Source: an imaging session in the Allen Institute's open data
# Some layer 5 neurons prefer faint gratings, and some fire when fast ones end

A stronger picture ought to drive the visual cortex harder. In the upper part of layer 5 in this mouse, that held only up to 20 to 40% contrast. At 80%, the same grating produced a brief burst, and within about a second mean activity was back at the level of a blank screen. Some neurons were firing hard, but others had been pushed below their resting level, and most cells that preferred faint gratings had stopped answering. When the strong grating also drifted fast, the largest average response came after it disappeared.

This is unexpected for these cells. A survey of the same mouse line with similar gratings found that layer 5 neurons preferred high contrast almost exclusively, and that pyramidal cells preferring faint patterns lay in the layers above (Millman et al., 2020, eLife). The present recording is one hour in one animal, so it cannot overturn that survey. It does show that faint-preferring cells can be common in layer 5, whether the mouse runs or stands still.

## The cells and the experiment

Layer 5 pyramidal neurons carry much of the output of the primary visual cortex, to other cortical areas, the striatum, the thalamus and the midbrain. Each sends an apical dendrite, the trunk, up towards the brain surface. The Rbp4 mouse line labels a mixture of these projection types, and the cells are assigned to layer 5 by that label and their shape. Here they made GCaMP6f, a protein that brightens when firing lets calcium into the cell.

A two-photon microscope followed eight planes, from 235 to 410 µm deep, in one patch of cortex 400 µm wide, 9.5 times a second. The lower planes held cell bodies, while the upper ones mostly cut through the trunks of the same cells. The 232 clearly active profiles therefore amounted to about 105 neurons. Each is counted once below, and silent cells are left out. Activity is given in noise units, meaning multiples of a cell's own frame-to-frame measurement noise.

The mouse, a 12-week-old male, had no task. It watched 1,093 drifting gratings in eight directions, each lasting two seconds and followed by one second of grey, with 27 blank trials mixed in. Two blocks varied contrast from 5 to 80% at a drift rate of one cycle per second (1 Hz). Two others varied drift rate from 1 to 15 Hz at 80% contrast. Six minutes of grey divided the session. The mouse was a keen runner and kept its wheel moving 78% of the time.

## Different neurons take different ranges of contrast

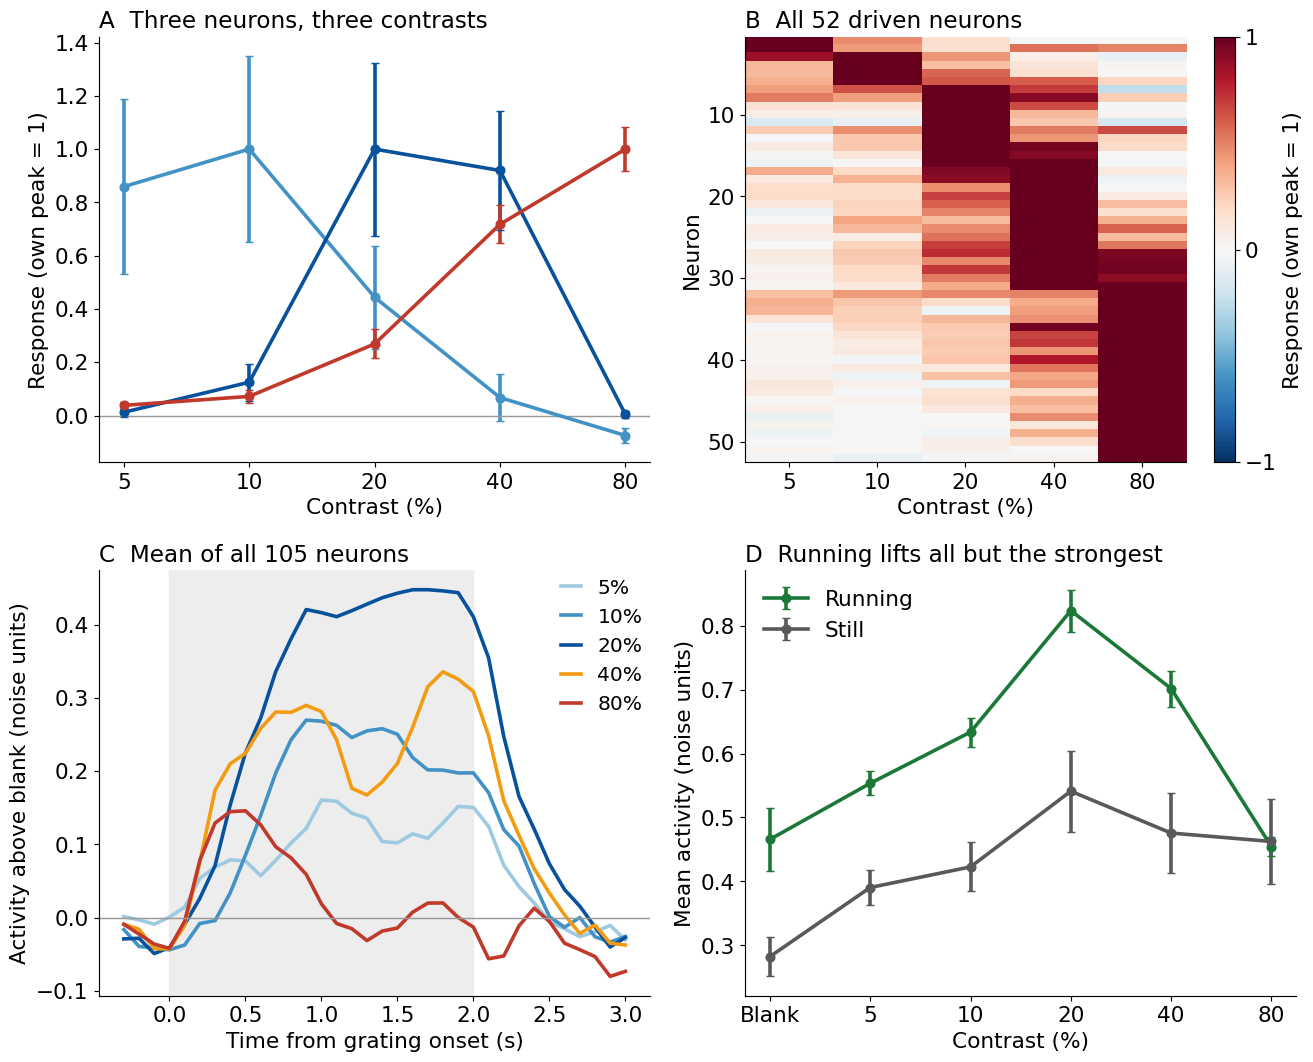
*A and B show responses in each neuron's best direction. C and D average all neurons and directions; the 80% points in D include 1 Hz gratings from the drift-rate blocks. Grey shading marks the grating; error bars are standard errors.*

Of the 105 neurons, 93 distinguished among the gratings of the contrast blocks, and 52 had a favourite that excited them reliably in separate trials. Among these 52, 16 responded best at 20% contrast or less, 15 at 40%, and 21 at 80%. The faint-preferring cells did more than level off. At 80%, in their own best direction, they gave a median of 2% of their peak response.

These were real preferences. Of 13 cells that favoured a faint grating in the first block, 11 again preferred it to the 80% grating half an hour later. The counts were much the same whether or not the surrounding glow of fine processes, the neuropil, was subtracted. Faint-preferring cells lay at much the same depths as the others. They reached half their peak after 0.7 seconds, against 0.3 seconds for cells that preferred 80%, but mostly because faint gratings act slowly. At 20% contrast, responding cells of both kinds took about 0.6 seconds.

Averaged over all neurons, activity rose 0.37 noise units above blank at 20% contrast and only 0.04 at 80%, and two thirds of the cells were less active at 80%. The size of that fall deserves less trust than its direction, because five very active cells supplied about three quarters of it. Without them, the response was level from 20 to 40% and about halved at 80%. Inferred firing events, which largely miss dips below rest, were also level from 20 to 40% and fell to 61% of that level at the highest contrast.

Less activity did not mean less information. The population's pattern identified the direction of motion on 24% of new trials at 5% contrast, 74% at 20% and 87% at 80%, where guessing gives 12.5%. But partly different cells carried the message. The response patterns at 20% and 80% correlated at only 0.36, whereas repeats correlated at about 0.6 for the 20% gratings and 0.87 for the 80% gratings. Contrast changed which neurons were active as well as how active they were.

The likely mechanism is inhibition that grows faster than excitation. In the layers above, Millman and colleagues found that somatostatin interneurons, which inhibit pyramidal cells, respond at high contrast. VIP interneurons, which inhibit the somatostatin cells, respond at low contrast. A pyramidal cell with sensitive inputs and strong somatostatin inhibition would then fire only within a window of contrast. No interneurons were recorded here, so this remains an interpretation.

## Running lifts the population, except under slow, strong gratings

The peak at 20% was much clearer when the mouse ran (panel D above). At that contrast, mean activity was 0.82 noise units during running and 0.54 during stillness. At 80% it was 0.45 and 0.46. The two effects differed more than chance would allow, although they rest on only 16 and 26 still trials, and the difference shrank by a third once the uneven mix of directions was allowed for (p = 0.03). Speed itself does not explain the peak, since the mouse averaged 12 cm/s at 20% contrast and 11 cm/s at 80%.

Running also raised activity on the few blank trials, though only slightly during the long grey period, so part of its effect may be a general lift. Strong gratings cancelled the lift only when they drifted slowly. At 2 to 15 Hz, running still raised mean activity from 0.39 to 0.47. Even at 1 Hz, individual responses benefited. Of 43 driven neurons seen often enough in both states, 36 answered their favoured gratings more strongly during running, including 13 of 15 that preferred 80%. Under a slow, strong grating, those gains were presumably balanced by losses elsewhere in the population.

VIP interneurons are known to respond to faint gratings mainly during running, which fits this pattern. But running enlarged the preference for faint gratings without creating it. When the mouse stood still, nearly nine in ten faint-preferring cells remained more active at 10 to 20% than at 80%. The survey included running mice too, so the particular mix of cell types sampled here may better explain the disagreement, though that is a guess. Pupil size was not available, so running cannot be separated from arousal.

## Strong gratings suppress many cells, and endings release some

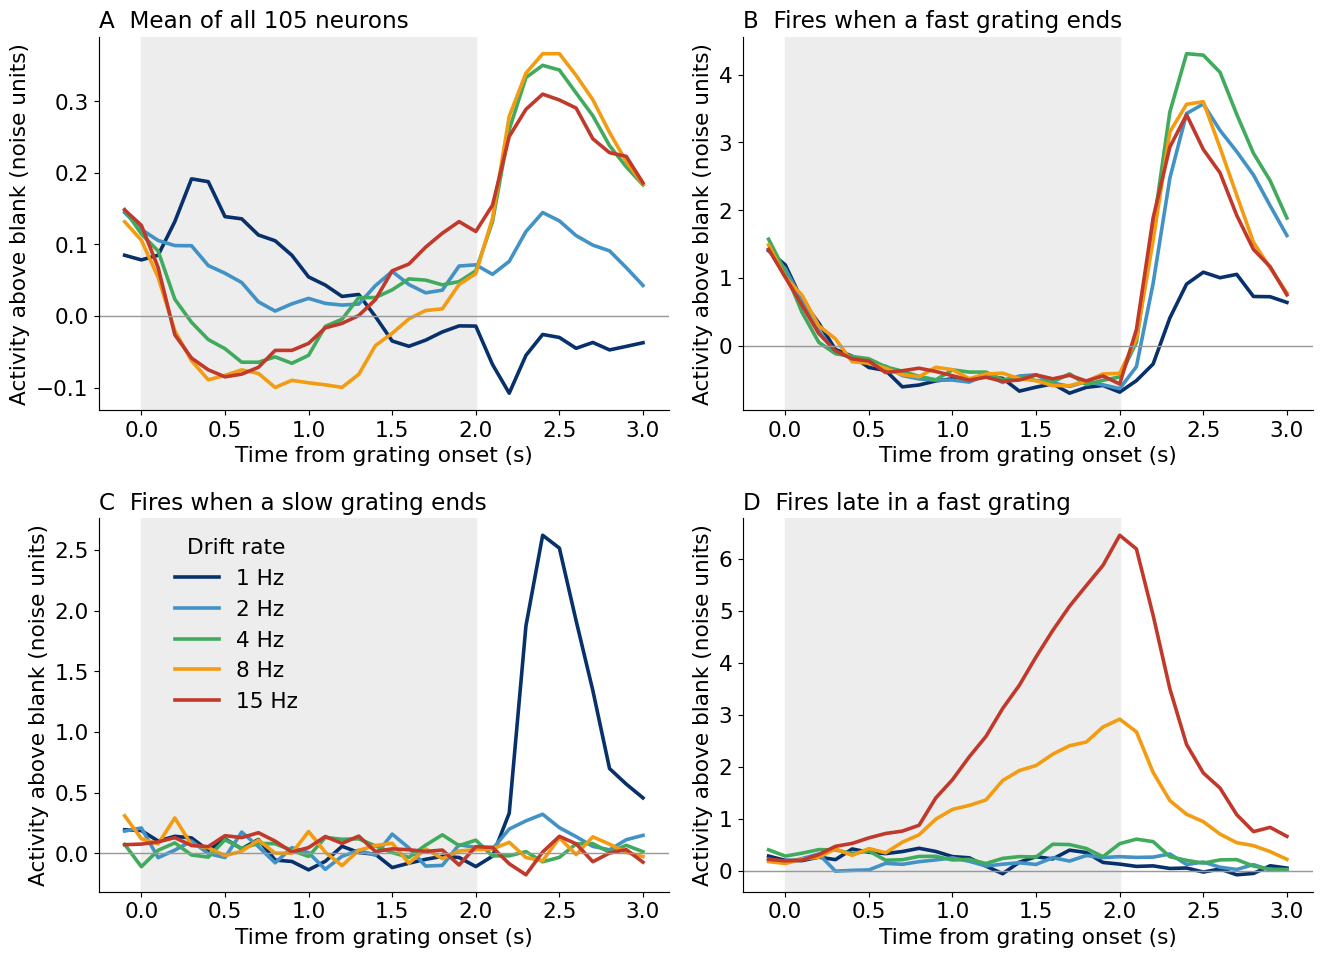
*All gratings here have 80% contrast, and directions are averaged. B to D are single neurons. The raised starting level in A and B is left over from the ending of the previous grating.*

During the last second of a slow, 80% grating, 35 of the 105 neurons fell below their activity on a grey screen, while 31 rose above it. Thirty of the suppressed cells remained so without neuropil subtraction. Fourteen passed a stricter comparison with the few blank trials alone. Suppression therefore affected somewhere between an eighth and a third of the population. About a quarter of these cells were excited at 10 to 20% contrast. The typical one barely answered faint gratings and began to be suppressed at 40%.

Fifteen neurons fired when a strong grating ended. They reached half their peak a median of 0.2 seconds after the screen turned grey. Five responded only after fast gratings of 4 to 15 Hz, six only after 1 Hz gratings, and four after both. They cared little about the orientation of what had vanished. On a scale from 0 for indifferent to 1 for perfectly selective, their median was 0.16, compared with 0.93 for the ordinary responses of cells that preferred slow drift.

Endings dominated the average response to fast motion. During gratings of 4 to 15 Hz, mean activity stayed near the blank level. In the second after them it rose by 0.29 noise units, nearly four fifths of the response to the most effective contrast, with five cells supplying about two thirds of the rise. This happened in both drift-rate blocks. The bursts persisted when the mouse held a steady speed, and also when it stood still, although they were then about a third smaller.

Release from inhibition is the obvious explanation, and 11 of the 15 ending cells were suppressed cells, compared with 24 of the other 90. Yet suppression alone did not predict the burst. The nine cells that fired after fast gratings were held down about equally by 1 Hz and 8 Hz drift, by 0.7 and 0.8 noise units. Afterwards they rose to 0.1 and 2.6 units above blank. Either fast gratings inhibit them more deeply than calcium can reveal, or the ending brings its own excitation.

The cells that fired only after slow gratings may have a different source. A slow pattern could leave a brief afterimage in the retina or thalamus, which a fast pattern would smear away. Whatever the cause, a target of this layer could tell from the identity of the bursting cells roughly how fast the vanished pattern had moved.

## Cells that prefer the fastest drift respond late

Of 49 neurons reliably excited in the drift-rate blocks, 24 preferred 1 Hz. Numbers fell to nine at 2 Hz, four at 4 Hz and two at 8 Hz, then rose again to ten at 15 Hz.

The cells that liked the fastest motion were, oddly, the slow responders. They took a median of 1.1 seconds to reach half their peak, compared with about 0.4 seconds for the 1 Hz cells, and several were still climbing when the grating ended (panel D above). Across the twelve cells preferring 8 or 15 Hz, the response to 15 Hz was about six times larger in the last half second than shortly after onset. They were also less selective for orientation, with a median of 0.54. One sharply tuned cell was an exception and responded within 0.2 seconds.

The indicator is unlikely to cause this delay, since it reported ending responses within a fraction of a second. Nor did the ramp come from the mouse braking, because it was about as large on running trials with and without slowing.

One guess is that the pathways driving inhibition adapt quickly to 15 Hz drift, so that a strong, fast grating gradually comes to act like a faint one. Across the population, however, a liking for 15 Hz was at best weakly related to a liking for faint gratings. Whatever its source, a one-second stimulus would have missed most of this response.

## The apical trunk follows the cell body, but not by a fixed amount

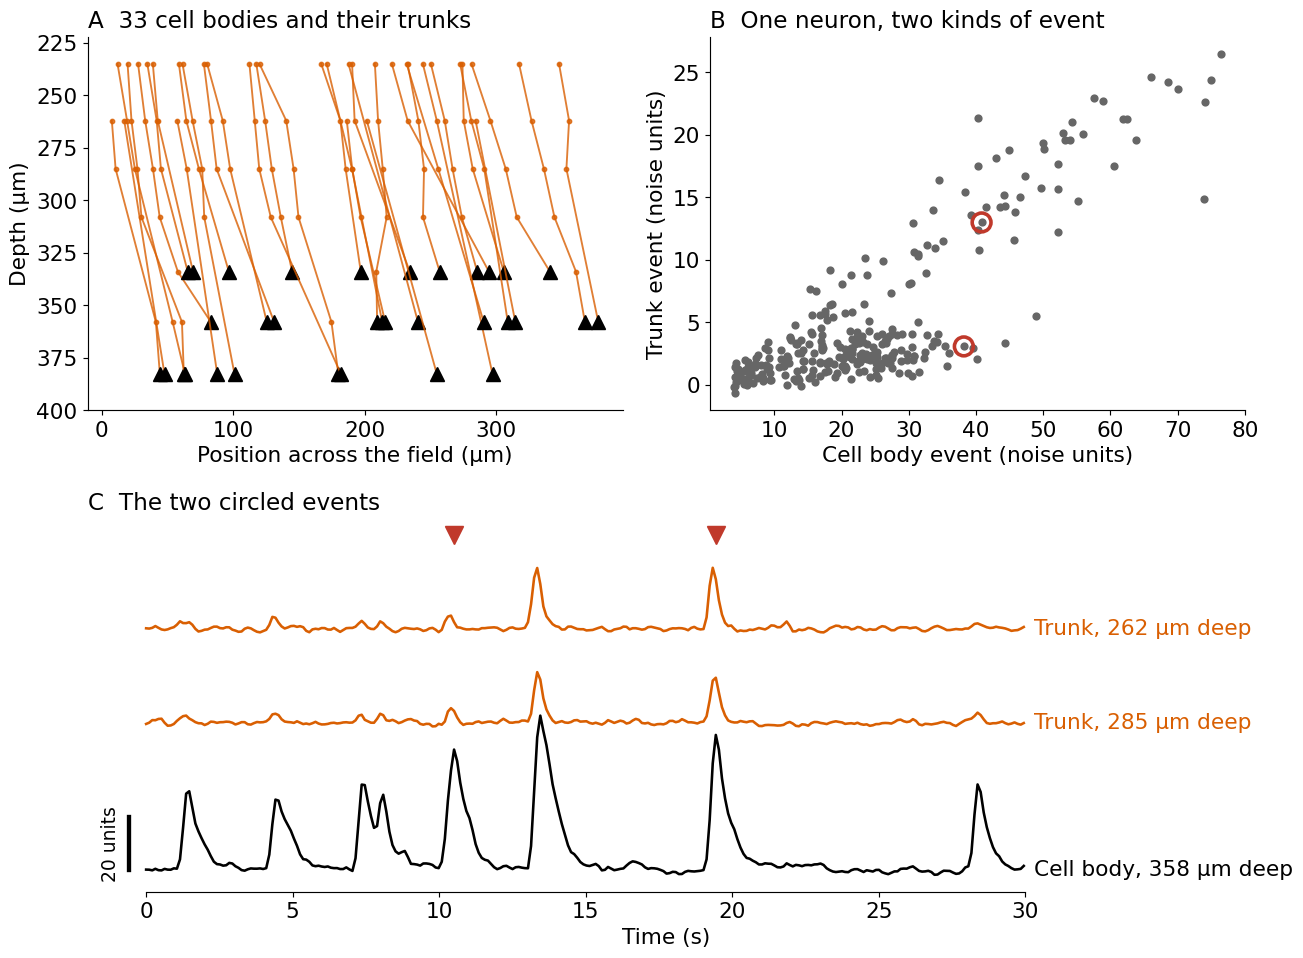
*A is a side view of neurons linked across planes by their shared activity; triangles are cell bodies. B and C show one of the clearest cases of variable coupling.*

Thirty-three cell bodies could be followed to a trunk 72 to 148 µm higher up. All but one trunk leaned the same way, as expected of parallel dendrites and not of light leaking between planes. Trunk and cell body had similar stimulus preferences, with a median correlation of 0.80, although shared activity was also how they were paired. On average the trunks, too, responded more at 20% contrast than at 80%.

In the typical neuron, nearly every trunk event came with an event in the cell body. The reverse was less certain. The trunk showed 99% of the largest quarter of cell-body events and about a third of the smallest quarter, where some trunk signals were probably just too dim to see.

Dimness cannot explain a second observation. Cell-body events of the same size could produce very different trunk signals, and in the neuron illustrated they fell into two nearly separate branches. Twenty-two neurons had enough events and a trunk visible in two planes. When the trunk signal was unexpectedly large in one plane, it was large in the other too (correlation 0.80, against 0.04 for fluctuations at rest). Among sizeable events matched at the cell body, the strongest third of trunk responses was typically two to three times the weakest third. In seven neurons the difference exceeded threefold.

Steeply rising events reached the trunk more strongly in 20 of the 22 neurons, though steepness explained little of the variation. This fits earlier work in brain slices, in which fast bursts of spikes invade the apical dendrite while slower trains fade on the way (Francioni, Padamsey and Rochefort, 2019, eLife). In awake mice, that study found coupling unaffected by visual stimulation. Here, events of matched size and steepness had larger trunk signals during 40 to 80% gratings than during fainter ones in 16 of 21 neurons (p = 0.004). The result is exploratory, but it argues against one simple account of the contrast effect, in which strong gratings shut down the trunk in general. When these cells did fire under a strong grating, their lower trunks took part at least as fully. The distant tufts, a main target of somatostatin cells, were not imaged.

## The neurons mark the start of a run more than they foretell it

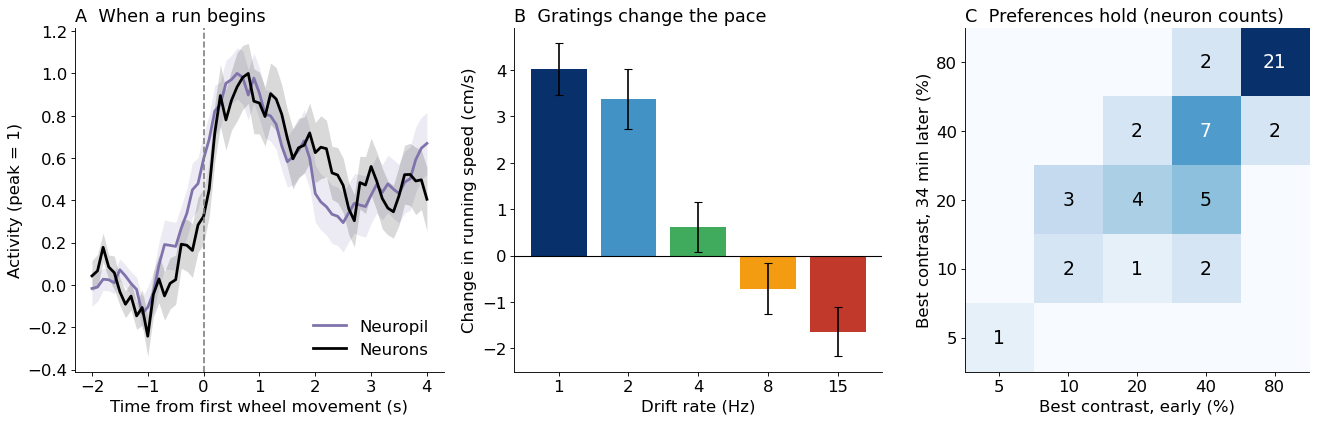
*A averages fluorescence over 70 run starts, with the usual response to each grating removed. B compares speed during a grating with speed just before it, in the drift-rate blocks. C shows the 52 reliably driven neurons.*

In the half second before the wheel moved, the neurons' fluorescence showed only a small rise that could have been chance (p = 0.1), and no single cell gave reliable warning. It climbed once movement began and peaked about 0.7 seconds later. At most about nine cells were individually excited in that first second. Nothing detectable preceded the stops.

The neuropil appeared to lead. In the half second before movement it had already reached about 40% of its level in the first second of running (p = 0.001). But the neurons' inferred firing events rose just as early, so this does not show input arriving ahead of firing. When starts were timed from the faintest twitch of the wheel, both leads shrank to a quarter or less and were hard to tell from chance. The early rise may therefore reflect small preparatory movements, or the arousal that comes with them.

Over the whole hour, 27 neurons were more active during running and 15 were less active, beyond what the gratings explained. Fewer than one in ten silent patches of tissue showed such a relation, which argues against simple brain movement.

Vision also acted on the running. The mouse sped up by 4.0 cm/s during 1 Hz gratings and slowed by 1.6 cm/s during 15 Hz gratings, with a graded change between them in both drift-rate blocks. Context mattered, since the same 1 Hz grating added only 1.8 cm/s in the contrast blocks. Nothing here shows that these neurons caused the adjustment, but the animal was reacting to the screen even without a task.

## Preferences last through the session

The two contrast blocks began 34 minutes apart. Of the 52 reliably driven neurons, 35 kept exactly the same best contrast, 21 of them at 80%, and 50 stayed within one step. Forty kept their best direction, and seven more switched to the opposite direction along the same axis. No cell moved between the faint range and 80%.

Those cells were chosen for reliability, which flatters them. Among all 93 stimulus-sensitive neurons, 60% kept their best contrast, where chance would give 21%. Their early and late tuning correlated at 0.59, only slightly below the 0.63 between interleaved trials. Most apparent change was therefore trial-to-trial variability, and any true drift was small. Response size was looser: 19 of the 52 changed more than twofold, on about seven trials per block, with no overall fading.

A neuron's contrast window thus appears to be a lasting property, at least over an hour, and may be set by its own balance of excitatory and inhibitory inputs. The open question is whether the faint-preferring, strong-preferring and ending cells are different projection types. If they are, different targets of layer 5 would receive quite different reports of the same grating.

